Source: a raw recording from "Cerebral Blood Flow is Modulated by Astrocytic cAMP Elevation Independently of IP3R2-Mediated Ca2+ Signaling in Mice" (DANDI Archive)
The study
Astrocytes wrap the brain's blood vessels. The authors ask whether raising astrocyte cAMP changes vessel diameter, and whether this needs calcium release through the IP3 receptor IP3R2. They raise cAMP with bPAC, a bacterial enzyme that makes cAMP under blue light.

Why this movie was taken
It is one of many recordings, from the comparison group for the bPAC mice. The mouse is a male, 11 weeks old, under ketamine-xylazine; the metadata list an Itpr2 (IP3R2 gene) mutant strain, but the caption says only control, so its genotype is unsure. Somatosensory cortex is seen from above with a one-photon macroscope. Left: albumin-mScarlet in plasma, so vessels are bright. Right: smoothed change from the first 18 s, -5% (black) to +5% (white). Bright lines along both walls mean widening, dark lines narrowing; one of each means movement. Blue light is on from 18.9 to 19.9 s; any overall dimming then is light leak. The clip runs 0 to 119.2 s, 0.8 s per frame (four raw frames averaged). Small sideways shifts were corrected and broad brightness changes divided out; slow, even vessel brightening can reflect background bleaching. Scale not recorded.

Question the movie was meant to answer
Does blue light itself, in a control mouse, alter the diameter of surface vessels, and if so when and where?

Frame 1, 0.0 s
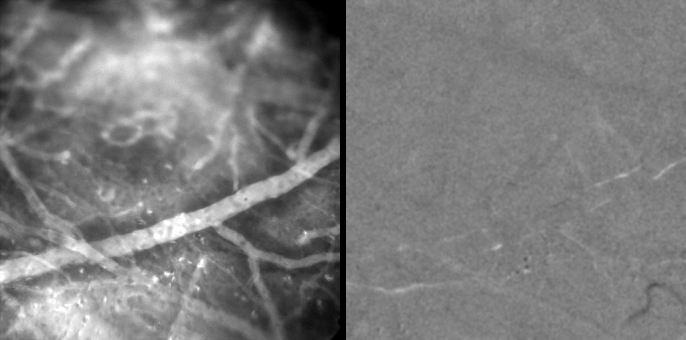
The cortical surface here is supplied and drained by pial vessels. A wide trunk crosses the field, giving off or receiving branches, with finer vessels around it and blurred ones outside the focal plane. Albumin-mScarlet stays in the plasma, so it outlines the lumen, not the wall. Whether the trunk is an artery or a vein cannot be settled from this frame. Arteriolar smooth muscle normally sets diameter through its contractile tone, in response to pressure, neurons, endothelium and astrocyte endfeet; veins change more passively.

In the bPAC mice, blue light should raise astrocyte cAMP. This control tests whether the light alone, by warming tissue or acting on smooth muscle directly, moves the vessels. Such light-driven dilation has been reported in mice without opsins. If this animal does lack IP3R2, IP3-driven astrocyte calcium release would also be reduced.

Light is still 19 s away, and the vessels are close to their resting average. The trunk has short bright stretches along both walls toward one end, suggesting slight local widening, while a small winding vessel beyond its branches is dark, so narrower or holding less plasma. Both are probably spontaneous tone or flow fluctuations, or residual motion, and set the background against which any response must stand out.

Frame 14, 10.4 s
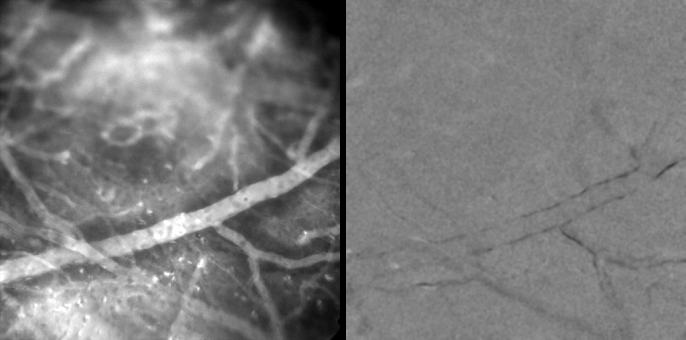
The trunk and its branches narrow together on their own, with the blue light still more than 8 s away. For the first 5 s they sit slightly wider than their resting average, with bright stretches along the walls. By about 7 s the signs are mixed: one trunk wall is still bright while parts of the trunk and its forked side branch have begun to darken. At 10.4 s dark lines run along both trunk walls and into the fork, so this is narrowing rather than sideways movement.

This is probably spontaneous vasomotion, in which smooth muscle cells cycle their calcium and tone together through gap junctions, commonly near 0.1 Hz. That makes an arteriole more likely for the trunk, though a passive response to a pressure change would look similar. The small winding vessel does not follow: it goes from dark to bright by 3–5 s, then fades, suggesting separate flow or tone. Any light effect must exceed this swing.

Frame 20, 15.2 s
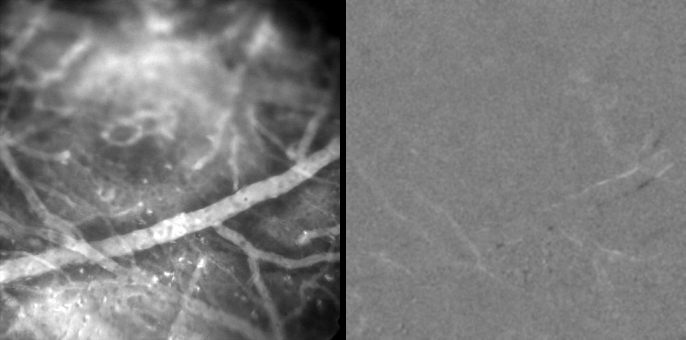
The trunk and its forked branch finish narrowing and relax again, all before the blue light. The dark wall lines are strongest at about 11.2 s, when the trunk is roughly 1.4% and the fork 2–4% narrower than rest; they hold through 12 s, then fade over 2–3 s. The fork recovers first: its two limbs are nearly back to average by 13.6 s, while the trunk still carries dark stretches at 14.4 s. By 15.2 s the fork and one trunk wall are faintly bright, but part of the opposite wall stays dark, so some of the trunk's signal here may be a small shift rather than widening. Vessels at the far end of the trunk also brighten slightly along their edges.

The reversal supports spontaneous vasomotion: smooth muscle calcium probably falls and the wall yields to pressure. The branch leading the trunk suggests local differences in tone, or simply a smaller vessel responding faster. One swing over roughly 10–15 s is slightly slower than 0.1 Hz, and a systemic pressure wave remains possible. The trunk is now back near rest, so the next turn of this cycle could fall close to the light and be mistaken for a response to it.

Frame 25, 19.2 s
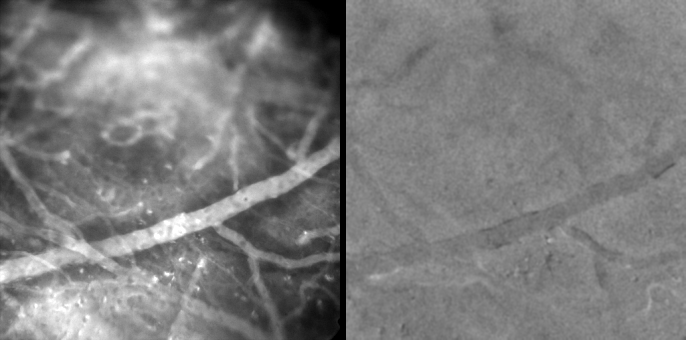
The rebound ends before the blue light comes on, and the trunk is turning back toward narrowing when the light arrives. The fork and one trunk wall are still slightly bright at 16.0 s, fade by 16.8 s and are near average at 17.6 s. At 18.4 s, just before the light, dark lines return on parts of both trunk walls and along the fork's stem. This is probably a weak renewed constriction, though the stem's opposite edge is faintly bright, so some shift contributes. The small winding vessel goes the other way, from dark at 16.0 s to bright at 18.4 s, again suggesting separate flow or tone.

At 19.2 s, with the light on, the trunk and fork darken across their whole lumens. That is leaked light diluting plasma contrast, not constriction. The wall lines seen at 18.4 s persist beneath it, so no light effect on diameter can be read yet. Any narrowing that follows would have begun before the light.

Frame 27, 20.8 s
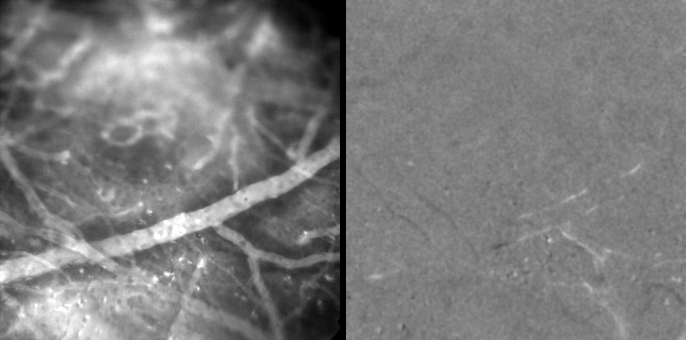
The trunk, its fork and the branch near its far end stop narrowing and widen together within about a second of the blue light ending. At 20.0 s, with the leaked light gone, the fork's stem is bright on one edge and dark on the other, so it has mainly shifted sideways, and the trunk's walls are mixed. By 20.8 s the trunk averages about 0.5% wider than rest, and bright stretches line both walls of its middle part. The fork and the far branch are about 2% wider, so the branches really dilate; only a stretch of trunk before the fork is still slightly narrow, with one wall dark.

Smooth muscle is probably relaxing along most of the tree. Blue light has relaxed it directly in opsin-free mice under the same anaesthetic, but there a single brief pulse widened arterioles by about 14% [PMC5290324]. This change is far smaller, and no larger than the swings before the light, so another turn of vasomotion explains it equally well. The small winding vessel dims from bright to dark, again out of step. Only a larger or longer widening would favour the light.

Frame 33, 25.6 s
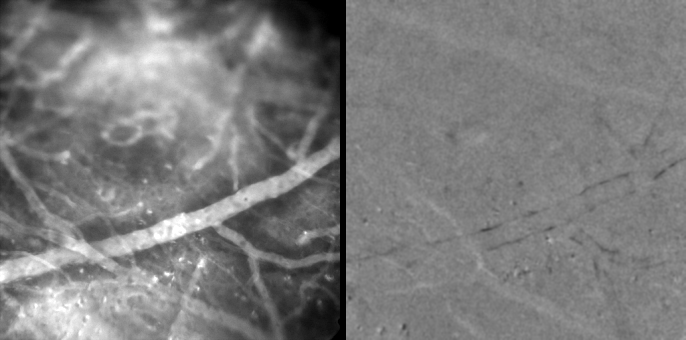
The trunk and its forked branch turn back to constriction, so the brief widening after the light did not grow into a sustained dilation. Both trunk walls are brightest at 21.6 s, fade by 22.4 s and are near average at 23.2 s. By 24.0 s dark lines edge the trunk and fork. The fork's lines are strongest around 24.8 s and begin to thin at 25.6 s, while the trunk's continue to strengthen along both walls, so the branch again seems to lead. The trunk has gone from about 0.6% wider than rest to about 0.9% narrower in 4 s.

Smooth muscle is probably contracting in another vasomotion cycle. The trunk has been widest near 4, 16 and 21.6 s, so the rhythm is irregular, with 6–12 s between peaks. This weakens the case for light-driven relaxation, though light could still have shifted the rhythm.

The vessel crossing the trunk brightens from 22.4 s across its lumen, without clear paired wall lines. It may be a vein carrying more plasma, or this may be background bleaching. The small winding vessel is darkest at 21.6 s, then recovers.

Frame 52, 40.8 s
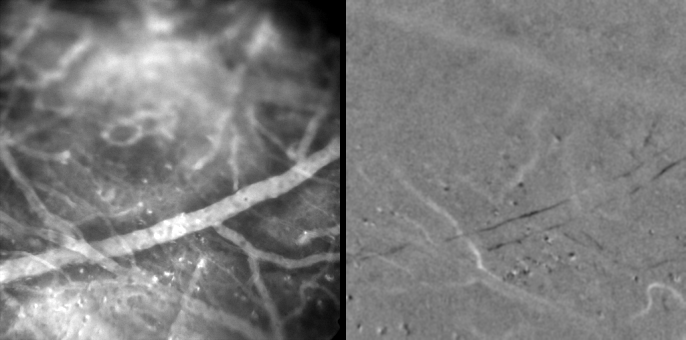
The trunk now stays constricted instead of completing another cycle, so its average tone has probably risen. Dark lines edge both walls, and the forked branch, most fully at 28.0 s. They persist on the trunk at 30.4 and 33.6 s, thin at 36.0 s without reversing to widening, then strengthen at 38.4 s and partly fade by 40.8 s. The trunk averages about 1.2% narrower than rest throughout, no deeper than the trough before the light but held for some 15 s instead of 2–3 s. A slower narrowing therefore lies beneath the oscillation. The fork still swings more widely, from near rest at 36–37 s to 2–4% narrow at about 39 s, although its mixed edges at 36.0 s partly reflect a shift.

Smooth muscle is probably holding more tone, perhaps from changing pressure, anaesthetic depth or a delayed effect of light; one recording cannot separate these. Sustained light-driven dilation of the trunk now looks unlikely.

The small winding vessel brightens along its lumen by 36.0 s and stays so, while the vessel crossing the trunk also brightens. Both may hold more plasma or fewer red cells, though bleaching of the background could contribute.

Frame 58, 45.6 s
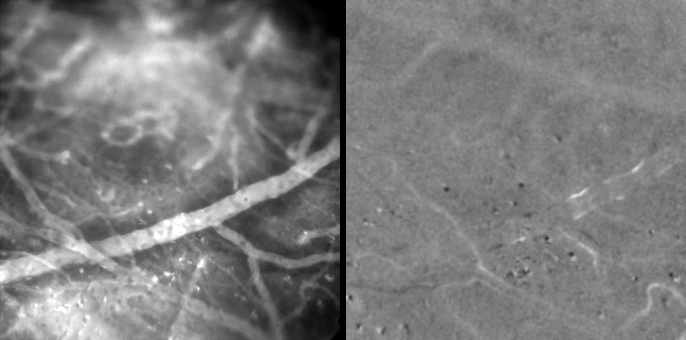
The trunk's constriction gives way first in one segment and then along its whole length. At 41.6 s a short segment just beyond the fork's origin begins to widen, with bright lines on both walls and a slightly brighter lumen between them, while the trunk on either side is still dark-edged. That segment leads by about 1–2 s and goes furthest, reaching some 2.4% wider than rest. The rest of the trunk follows, mostly between 43 and 45 s, rising from about 1.4% narrower than rest at 39 s to rest or slightly above by 45.6 s. The fork's stem widens too, from 3% narrow to about 1% wide, while also shifting sideways.

A whole-vessel shift or pressure rise would hardly start in one short segment beside narrowed ones. Smooth muscle has probably relaxed locally, with relaxation then spreading along the coupled wall or a common drive reaching the neighbours later. This favours an arteriole. The raised tone lapses after about 15 s. Starting about 22 s after the light, this could be spontaneous, or a late light effect; timing alone cannot decide. The small winding vessel stays bright.

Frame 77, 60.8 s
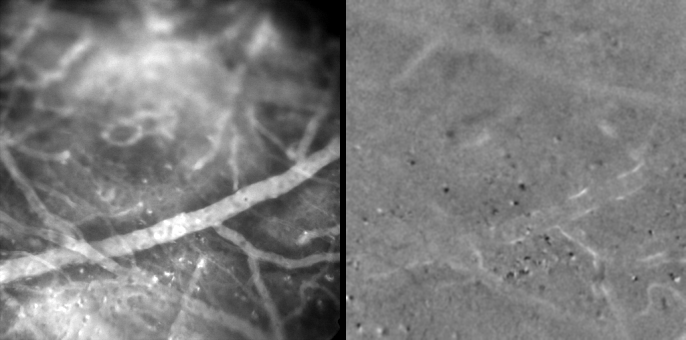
The trunk and its branches keep swinging together, narrowing, relaxing, narrowing slightly and then widening clearly at 60.8 s. By 48–50 s the trunk is about 0.8% narrower than rest and the fork 1–4%, so this is real constriction even though the dark line shows mainly on one trunk wall; a small shift makes it lopsided. The trunk returns close to rest by about 53 s, while the fork's stem is dark on one edge and bright on the other at 52.8 and 56.0 s and has mainly shifted. After a weak narrowing near 58 s, every stretch of trunk widens at 60.8 s, most in the segment beyond the fork's origin, and the stem is about 2% wider.

Smooth muscle is probably cycling across the whole tree, about 8 s between peaks, with a larger swing in that segment. Coming about 41 s after the light, this fits vasomotion better than a direct light effect.

The small winding vessel fades at 48.0 s and returns by 58.4 s. At about 47 s the narrow vessel crossing the trunk dims while the wider vessel it joins brightens and stays so, probably as their shares of plasma and red cells change.

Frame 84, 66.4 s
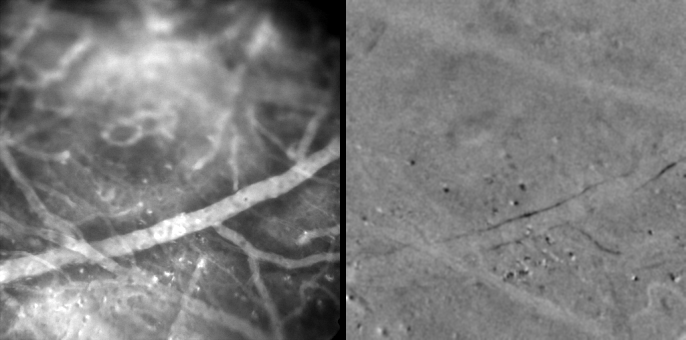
The trunk's widening peaks, reverses and gives way to narrowing within about 3 s, now more than 40 s after the light. At 61.6 s every stretch of trunk is wider than rest, by about 0.9% on average and 2% in the segment beyond the fork's origin. By 64.0 s most of this has gone, while one wall near the fork already darkens.

By 66.4 s the whole trunk has narrowed, by about 1.2% on average, and the fork by 2–3%. This is true constriction throughout the tree. The dark lines still look uneven, heavier on one wall over most of the trunk and on the other near the far end, because the vessel has also shifted or bent by roughly half a percent of its width.

Smooth muscle is probably regaining tone along the trunk and fork together, in a vasomotion swing of about 2% over 5 s; nothing links this turn to the light. The small winding vessel brightens to 62.4 s, then dims, loosely in step this time.

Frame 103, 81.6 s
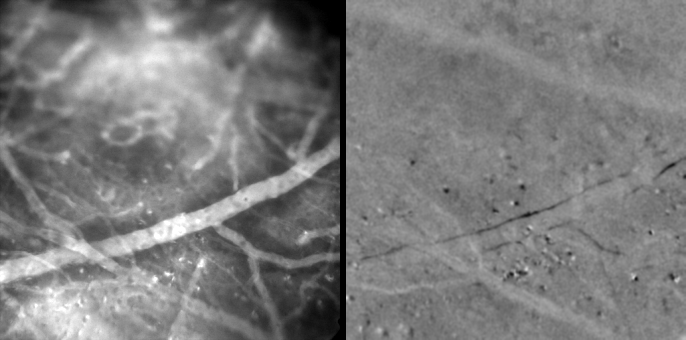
The trunk partly relaxes, then constricts more deeply than at any earlier moment, more than 50 s after the light. Near 71.2 s its dark wall lines thin, and beyond the fork it returns to rest or just above, so the relaxation is slight but real, with some shift adding to the bright wall there. Constriction returns by 73.6 s, is strongest around 76.8 s, when the trunk is about 2% narrower than rest, and eases only a little by 81.6 s.

The fork's stem is bright on one edge and dark on the other at 68.8 s, so it was shifting. At 76.8 s both edges near its origin darken, and dark lines reach both limbs, which are 4–5% narrow; the branch near the trunk's far end narrows as much. The trunk remains lopsided, with one wall dark for most of its length, so a small displacement adds to the narrowing. Smooth muscle is probably cycling over about 10 s on a raised tone.

A fine vessel crossing the trunk brightens from 68.8 s, followed by a connected branch that is clearest at 79.2 s. Plasma-rich, red-cell-poor blood is probably passing through. The winding vessel brightens at 71.2–76.8 s, then dims, out of step with the trunk again.

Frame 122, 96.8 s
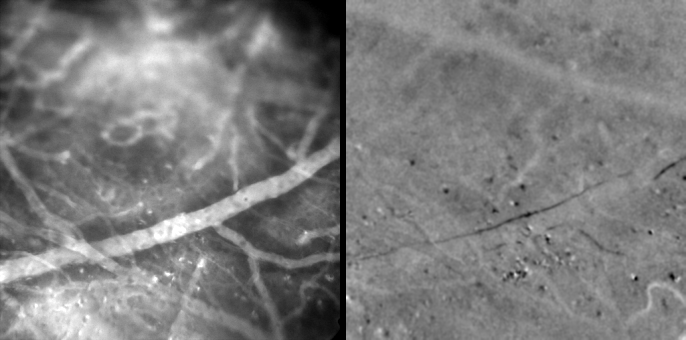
The trunk stays mildly constricted along its whole length, and only its small tone swings continue, now up to 77 s after the light. It relaxes from about 1.5% narrower than rest at 84.8 s to 0.8% at 91.2 s, as its dark wall line shortens, and the fork returns nearly to rest by 94 s. By 96.8 s the trunk is about 1.4% narrow and the fork 2–3%. The dark line lies mostly on one wall and changes sides near the far end because a slight bend adds to this narrowing. The raised tone therefore persists.

The fine vessels change more. At 84.8 s the branch joining near the confluence fills abruptly with bright plasma along its outer part while the last stretch before the junction is dark; by 86.4 s the brightness reaches the junction. A plasma-rich column is probably moving toward the wider vessel, which makes these likely venules. The narrow vessel crossing the trunk brightens at 86.4 s, dims at 92.0 s and brightens again at 94.4 s, continuing as a streak along one side of the wider vessel it joins, as if a plasma-rich stream flowed beside redder blood. The branch fades after 90 s, while the winding vessel is bright from about 87 s. The different timing argues for local red-cell traffic over uniform bleaching.

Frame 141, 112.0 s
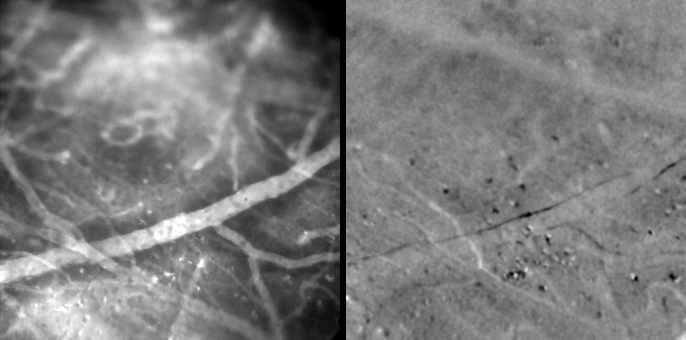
The whole arteriolar tree constricts at 108–109 s, its deepest narrowing yet, now about 89 s after the light. The trunk is already 1–1.5% narrower than rest, then reaches about 2.4% at 108.8 s, with every stretch taking part and the fork and far branch 3–5% narrow. Dark lines edge both walls most clearly beyond the fork; elsewhere the lopsided dark wall partly hides the second line. By 112.0 s the trunk has eased back to about 1.4%. Smooth muscle has probably raised its tone throughout the tree, a swing like those before the light but starting from a narrower vessel.

The presumed venules change faster. The wider one brightens across most of its lumen at 99.2 and 104.0 s, when the narrow vessel crossing the trunk is faint. When that vessel is bright, at 101.6 and 112.0 s, the wider one carries mainly a one-sided streak past their junction. A small tributary opposite brightens at 99.2–101.6 s, then darkens. This supports streams with different red-cell content running side by side, with little mixing. The winding vessel dims at about 106 s, brightens again by 108 s and dips at 112.0 s; such flickering would not come from bleaching.

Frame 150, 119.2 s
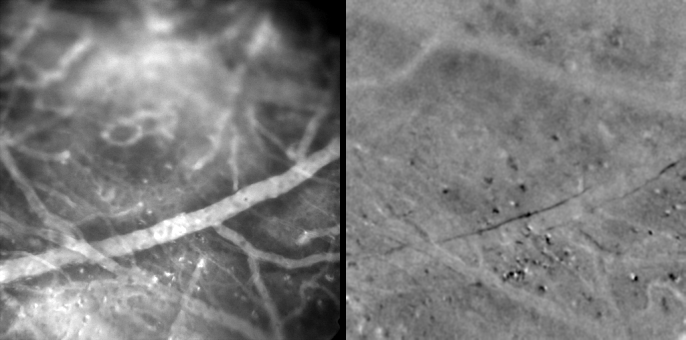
The trunk constricts once more and begins to relax as the recording ends, almost 100 s after the light. The narrowing deepens along the whole trunk to about 2% at 115–117 s, with dark lines on both walls clearest beyond the fork's origin, and eases to about 1.3% by 119.2 s. The fork follows the same course, from 2–5% narrow to 1–2%; its stem's dark edge fades on one side more than the other, so a slight shift adds to this. Smooth muscle is probably completing another small tone swing.

The winding vessel brightens at 113.6 s, nearly vanishes by 118.4 s and partly returns at 119.2 s. A blurred vessel on the far side of the trunk brightens in the last moment only. Red-cell content probably still fluctuates locally.

Overall, light produces no clear, sustained dilation here. The brief widening after it resembles earlier swings. The later mild constriction involves the trunk and its branches alike, so it is more than motion; it could reflect drifting tone or a delayed light effect, and an unlit recording would be needed to separate these.

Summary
Pial arterioles set their diameter through smooth-muscle tone, while albumin-mScarlet marks the plasma inside. The wide trunk is probably an arteriole: it, its fork and a far branch change width together in irregular swings near 0.1 Hz, while a wider crossing vessel, probably a vein, does not. In other work pial arterioles fluctuate this way and venules hardly do [PMC12096159]. Swings are small, 1–2% in the trunk and 2–5% in the branches. Before the light, the tree narrowed at 10–12 s, recovered by about 15 s, and began narrowing weakly at 18.4 s. Light leak dimmed whole lumens at 19.2 s. The tree widened at 20.8–21.6 s, then narrowed from 24 s and stayed about 1.2% narrow to 40 s. It relaxed at about 45 s and 61 s, most in a segment beyond the fork's origin. Narrowing returned from 66 s and lasted to the end at about 1.4%, deepest near 77, 109 and 117 s. A small bend or shift makes it look lopsided. Vasomotion on a slowly rising tone best explains this. Fine vessels, some probably venules, brightened and dimmed out of step with the trunk, probably as their plasma and red-cell content varied.

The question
The movie answers this partly. Blue light produces no clear, sustained dilation of the trunk or fork. The widening at 20.8–21.6 s (about 0.6% in the trunk, 2% in the branches) has suitable timing for direct smooth-muscle relaxation, but it is no larger than the swings before the light and reverses by 24 s. Direct photodilation in opsin-free mice under ketamine-xylazine was about 14% for a single brief pulse [PMC5290324]. The dimming at 19.2 s is leak. The narrowing at 24–40 s and after 66 s is real, since trunk and branches share it, but could be a delayed light effect or drifting tone. In four other lit control recordings, clearly outlined vessels did not share it: one trunk widened by 1–3%, and the others mostly stayed within about 1%. In a bPAC recording, arterioles widened by about 10%. This favours drift. A small effect cannot be excluded from one light pulse, without an unlit recording or a known genotype.

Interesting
1. One short trunk segment beyond the fork's origin starts to widen about 1–2 s before its neighbours at 41.6 s and reaches about 2% at 45 and 61 s, two or more times the widening of most of the trunk. Relaxation may start there and spread through coupled smooth muscle, or local nerve or glial signals may be stronger. Confidence is moderate. Line scans at several sites with smooth-muscle calcium imaging would test this.

2. At 84.8–86.4 s a bright plasma column advances along a fine branch toward the wider vessel it joins, and from 94 to 112 s a second tributary continues as a one-sided streak there. Plasma-rich and redder blood may run side by side in venules, with upstream branches varying their red-cell supply. Confidence is moderate. Fast two-photon scans with labelled red cells would test this.

3. Bright puncta beside the trunk may be perivascular or meningeal macrophages that took up albumin. Several become bright–dark spots that grow from about 20 s, displaced by up to about 2% of the trunk's width in different directions while the surrounding tissue moves much less; others simply dim, as trapped dye would when bleaching. Slow movement or shape change of cells is possible. Confidence is low. CD206 labelling and tracking against fixed landmarks would test this.

